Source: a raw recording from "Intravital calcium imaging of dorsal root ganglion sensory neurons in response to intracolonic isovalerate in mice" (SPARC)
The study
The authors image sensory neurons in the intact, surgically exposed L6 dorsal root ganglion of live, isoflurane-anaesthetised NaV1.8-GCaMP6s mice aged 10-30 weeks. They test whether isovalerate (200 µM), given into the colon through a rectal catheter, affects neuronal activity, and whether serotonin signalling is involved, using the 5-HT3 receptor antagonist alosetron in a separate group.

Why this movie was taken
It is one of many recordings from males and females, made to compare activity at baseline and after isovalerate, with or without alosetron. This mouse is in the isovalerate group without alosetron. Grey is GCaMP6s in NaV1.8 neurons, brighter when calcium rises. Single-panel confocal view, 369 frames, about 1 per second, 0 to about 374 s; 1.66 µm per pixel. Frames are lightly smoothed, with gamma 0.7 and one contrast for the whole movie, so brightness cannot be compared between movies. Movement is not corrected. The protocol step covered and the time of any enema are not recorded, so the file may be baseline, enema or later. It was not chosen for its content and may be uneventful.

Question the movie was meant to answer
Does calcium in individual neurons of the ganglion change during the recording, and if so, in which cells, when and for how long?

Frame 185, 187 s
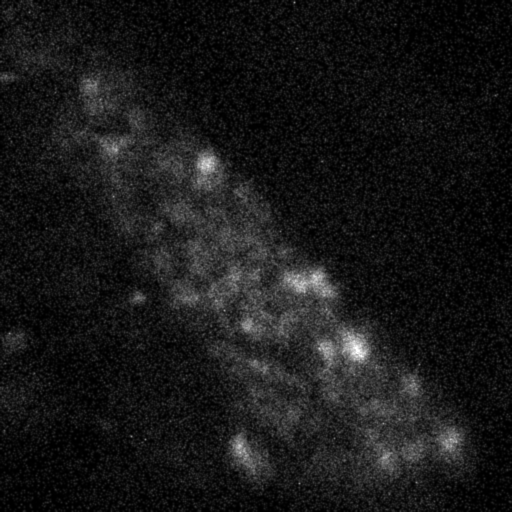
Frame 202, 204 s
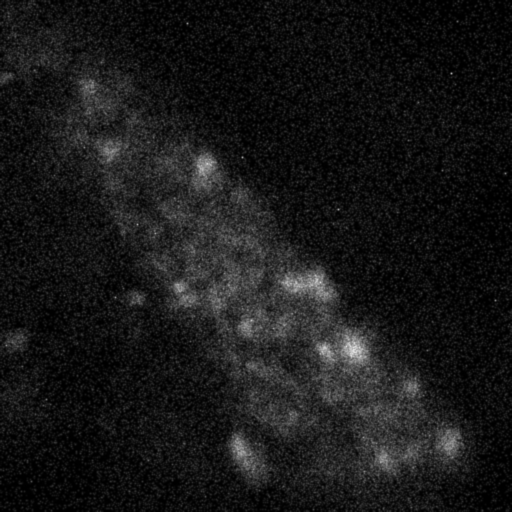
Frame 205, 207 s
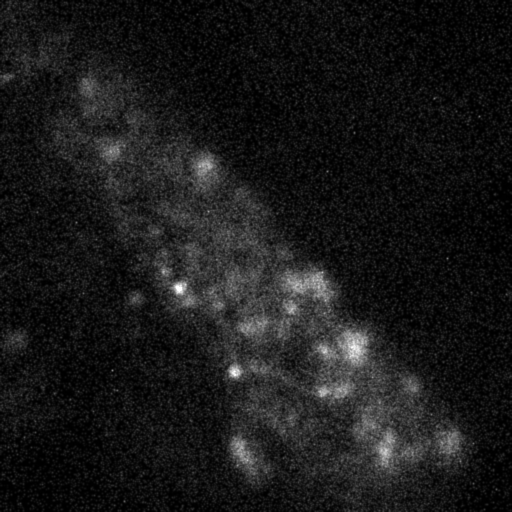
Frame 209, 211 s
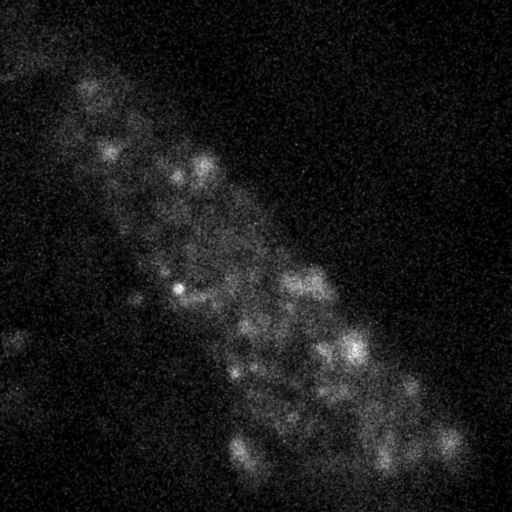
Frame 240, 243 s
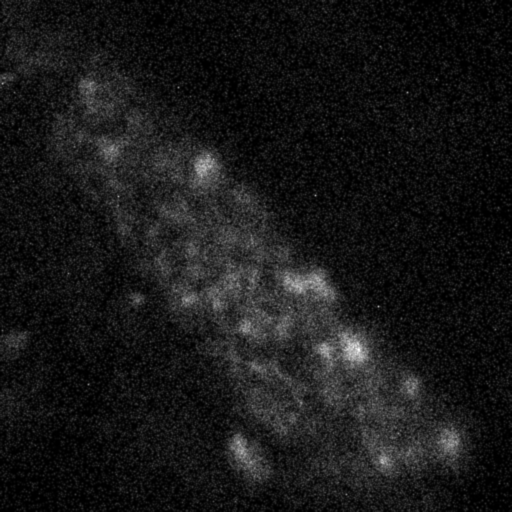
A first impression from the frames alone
At least thirteen scattered, normally dim neurons discharge within a few seconds, once in 374 s. Seen: the 207 s frame shows many compact somata raised that are dim at 202 s and again at 224-243 s, while the bright edge neurons stay level. Known: spontaneous clustered firing of neighbouring DRG neurons has been reported after nerve injury but not in uninjured ganglia, and these responders are mostly not neighbours. Inference: a shared peripheral event (contraction, distension, posture change, handling or an enema) is more likely than an origin within the ganglion. The cause is not recorded.

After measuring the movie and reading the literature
Scattered sensory neurons fire together once
In one recording from a living mouse's sensory ganglion, 13-14 mostly quiet, scattered nerve cells lit up within about five seconds of each other, while the tissue was shifting slightly; what excited them is not recorded.

What cannot be tested comes first: there is no enema time, organ pressure, breathing or nerve block, so the cause of this event is inference.

What is seen is solid. Around frame 204, 12-14 compact somata, mostly dim before and after, brighten and fade within seconds, visibly in single frames. Thirteen sites start within six frames; 500 shuffles never exceeded six. The event is the largest rise outside its own window in 14 of 14 chosen cells, although one is a tie and two may be a single neuron. At the 12 cells tested, moving the pre-event image by up to 4 px produces at most 0.054 where rises of 0.19-0.73 were seen; four of four bright edge cells do not rise. Diffuse tissue brightening of 3-5% and clustered falls show that some blur, movement or depth change accompanies it.

The first reader was right about a scattered, near-synchronous event, but 'once' applies only to the mass burst: the lead neuron fires at three other times and a few others are active later.

The ganglion shifts about 3 µm beginning around frame 185. With responders masked, the fastest 20 frames are 187-207, so the shift starts before and overlaps the burst. This suggests that something happened in the body or preparation. It is one coincidence: other shifts bring no burst, the lead neuron is not significantly tied to displacement, and two candidate clusters in other movies follow no unusual shift.

I favour a single shared peripheral or body input, at about 65%. Ex vivo, stimulating the colon recruits many L6 somata and moves the ganglion. Traction on the exposed root is the main rival. Nerve-injury clustered firing is the nearest in vivo resemblance; it involves adjacent injured cells and was reported absent without injury. Here proximity is borderline (p 0.053) and the latency trend disappears without two late cells, so a local origin is unlikely but open.

Across five other movies, none repeats the event convincingly; two contain weaker candidates, one failing correction for multiple tests and one accompanied by nearly equal falls. The statement is therefore limited to one event in one mouse.

The record does not mention such episodes; the likely parent paper could not be opened. The practical point is modest: in this recording one shared event supplies a large part of the 'active' cells (13 of 27 detected sites), so they are not independent observations.

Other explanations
1. Direct traction or mechanical excitation of the exposed root or ganglion by the tissue shift (about 20%, raised because displacement overlaps onset). Against: another step of about 1 px gives no burst; vessel poking in uninjured ganglia evoked nothing in 8 of 8 control mice (PMC12140901), though that is not traction.
2. Intraganglionic clustered firing or coupling (about 9%). For: borderline clustering p 0.053; latency trend along the axis rho -0.59, p 0.03. Against: the trend falls to rho -0.35, p 0.27 without two late cells; reported absent in uninjured DRG. Surgical injury is not excluded.
3. Chemical action of isovalerate through serotonin (about 4%): the onset and offset within seconds fit poorly; the alosetron-mouse cluster is too uncertain to count against it.
4. Motion, focus or display artefact (about 2%) as the main cause: in-plane motion excluded by a check. Depth change was not measured directly; it could add or hide dim cells, but level edge cells and staggered single-cell decays do not fit a common focus change.
5. Chance coincidence: p 0.002, floor of 500 shuffles.

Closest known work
Nearest opened: PMC12140901 (passages): clustered firing in mouse DRG in vivo. Same: sporadic joint discharge of many DRG neurons. Differs: adjacent injured neurons, linked to vessel motion; never seen in uninjured or sham DRG. What is left as new here is one example in a ganglion without deliberate nerve injury, with mostly non-adjacent cells, and with an unrecorded, possibly imposed, trigger.
PMC6513768 (opened, passages): ex vivo colorectum and DRG; 90.8% of 791 colorectal afferents in L6, responding to distension or shear. Same: many L6 somata recruited by an organ stimulus. Differs: imposed, ex vivo.
PMC7991386 (opened, passages): ex vivo colonic stimulation usually moves DRG images more than 30 µm. Same: movement with firing. Differs: about tenfold larger, imposed; warns of motion artefact.
PMC6625980 (opened, passages): spontaneous transients in 4.3% of DRG neurons under anaesthesia; no synchronous episode in the passages read.
PMC11017743 (opened, passages): spontaneous activity after inflammation; none in the passages read.

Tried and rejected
Peak counting on an event-maximum image: no excess at 0.04 (142 against 118-165 in control windows); clear at 0.08 (30 against 2-12). Falls cluster at the event too (15 of 34 at z > 7); halo subtraction and displacement are the likely reasons but were not separated. Lead neuron tied to displacement: p 0.069. Wave along the ganglion: p 0.27 without two late cells. Displacement as a general trigger of clusters: 0 of 2 candidate clusters elsewhere. Clear repetition in other movies: not supported.
Projection and averaging: detection used 3-frame means and smoothing, but the rises are visible in single frames, so averaging did not make them. The movie is one confocal view, gamma-adjusted; rises are within one contrast. Overlap of cells in depth could change the count.

